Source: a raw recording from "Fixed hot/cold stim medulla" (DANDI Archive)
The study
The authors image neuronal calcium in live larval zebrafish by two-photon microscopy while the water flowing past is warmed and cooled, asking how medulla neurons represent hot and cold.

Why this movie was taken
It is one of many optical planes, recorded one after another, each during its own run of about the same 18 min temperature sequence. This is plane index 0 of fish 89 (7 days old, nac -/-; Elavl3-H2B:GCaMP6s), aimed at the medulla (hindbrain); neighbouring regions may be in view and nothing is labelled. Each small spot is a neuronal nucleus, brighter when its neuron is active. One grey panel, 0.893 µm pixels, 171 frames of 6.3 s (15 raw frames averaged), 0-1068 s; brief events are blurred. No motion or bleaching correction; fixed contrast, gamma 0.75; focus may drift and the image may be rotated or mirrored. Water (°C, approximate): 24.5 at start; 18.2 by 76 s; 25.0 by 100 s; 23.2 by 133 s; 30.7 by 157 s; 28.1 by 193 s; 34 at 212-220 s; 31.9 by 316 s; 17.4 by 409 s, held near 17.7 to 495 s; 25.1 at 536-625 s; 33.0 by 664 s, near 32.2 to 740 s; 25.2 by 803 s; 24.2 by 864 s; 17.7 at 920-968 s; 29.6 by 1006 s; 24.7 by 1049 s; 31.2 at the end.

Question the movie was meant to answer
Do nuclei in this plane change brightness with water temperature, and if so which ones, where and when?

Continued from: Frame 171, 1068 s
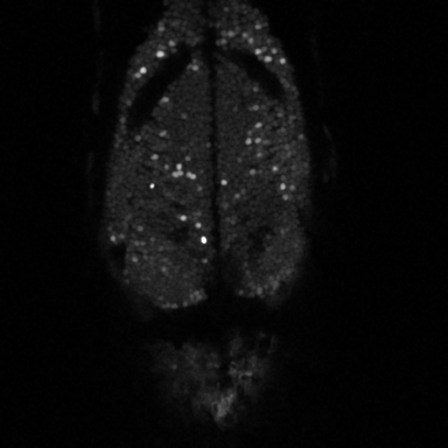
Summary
In larval zebrafish, sensory neurons pass temperature signals to hindbrain circuits that adjust swimming. Here H2B:GCaMP6s reports that activity, seconds late, in neurons on both sides of what is probably the dorsal medulla. Two near brain-wide surges, at 13-25 s and 993-1011 s, came with tissue movement and collapsed quickly, so they probably reflect struggle or arousal. The first looks spontaneous. The second came during rapid warming out of the cold and recurs at the same point in two other planes of this fish.

Between them a sparse set repeatedly followed cooling: columns along the inner borders of the nucleus-poor bands, a medial cluster and its counterpart pair, narrow-end cells and the interior of one lobe. Of 367 nuclei followed, 59 brightened in all three coldest periods and only one dimmed in all three. At the end of the two long holds, the typical cell still kept about half to two thirds of its rise, and it lost nearly all of it by about 540 s and 986 s on rewarming. Columns and medial cells also fired near 32 °C (704-754 s) and part-way near 25 °C, so many combine cold level with falling temperature or release from heating. The counterpart pair is nearer to a pure cold signal. The lobe rims fired strongly at 408-434 s, then waned in steady cold, which suggests adaptation.

Heating drove few cells. One nucleus beside the midline near the lobe lit on every heating, and a few caudal nuclei stayed bright through sustained warmth.

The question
Mostly answered for cold, partly for heat. Yes, nuclei change brightness with temperature. Cold or cooling responses are clearest: the inner-border columns and medial cluster are bright at 82, 408 and 936 s, in nearly the same nuclei, and weaker at 547, 986 and, for the columns, 1068 s. The counterpart pair is on at about 38-94, 396-515 and 892-980 s and otherwise mostly off, apart from firing at 823-842 s and brief flashes.

Heat responses are sparse. The midline nucleus lights at 151-163, 201-220, 641-704 (with a dip near 679 s), 993-1018 and 1062-1068 s, usually as the water is rising and before any plane shift. It also fired in the first surge and weakly at other brief activations, so arousal may contribute. A caudal nucleus beside the midline stays bright at about 182-352 and 650-775 s and is dim in the cold, as a warm-level cell would be. Most of the broad brightening at 163 and 220 s came with movement.

Limits remain. The tissue drifts with temperature and is displaced for 20-30 s after most heatings (about 170-182, 226-239, 660-685 and 1012-1037 s), which blurs heat tuning. Surges mask tuning at 19 and 999 s. Level, rate and adaptation are not cleanly separated. Neighbouring planes support the dorsal medulla, but no marker identifies the cell types.

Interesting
1. A heating-responsive neuron sits about 5 µm from a neuron that prefers cold. Beside the midline near the lobe, one fires at 151-163, 641-653 and 1068 s and its neighbour at 57-82, 383-450 and 880-980 s. I am fairly sure of the opposite timing, less sure that heat rather than arousal drives the first. Many random heating ramps with tail recording would separate them, and single-cell ablation or tracing could show whether they inhibit each other.

2. The lobe rims and inner edges fire strongly in only one of three colds. At 427 s the inner edges are nearly four times brighter than at 936 s, although the water was equally cold. In one lobe activity spreads from the outer rim to the inner edge between 358 and 421 s, and the last-recruited cells stop first. The difference between colds is firm, the last-on, first-off order is moderate because it is weak in the other lobe. The longer, deeper fall from 32 °C may be what matters. Equal cold steps from different starting temperatures would test this. The difference between the lobe interiors is probably tilt, since at other depths both brighten in every cold.

3. Rapid warming after long cold triggers a whole-medulla surge in three of four planes examined in this fish, yet an equally fast heating from 26 °C at the end did not by 1068 s. Both surges in this plane recruit the lobes far less than the middle. The starting half is not consistent: one half leads at 993 s, neither clearly does at 13 s. Confidence is good for the timing and low for the state behind it. Warming steps from cold and from neutral temperature, with tail recording and paralysed controls, would test whether prior cold sensitises the response and whether motor drive or feedback recruits these neurons.

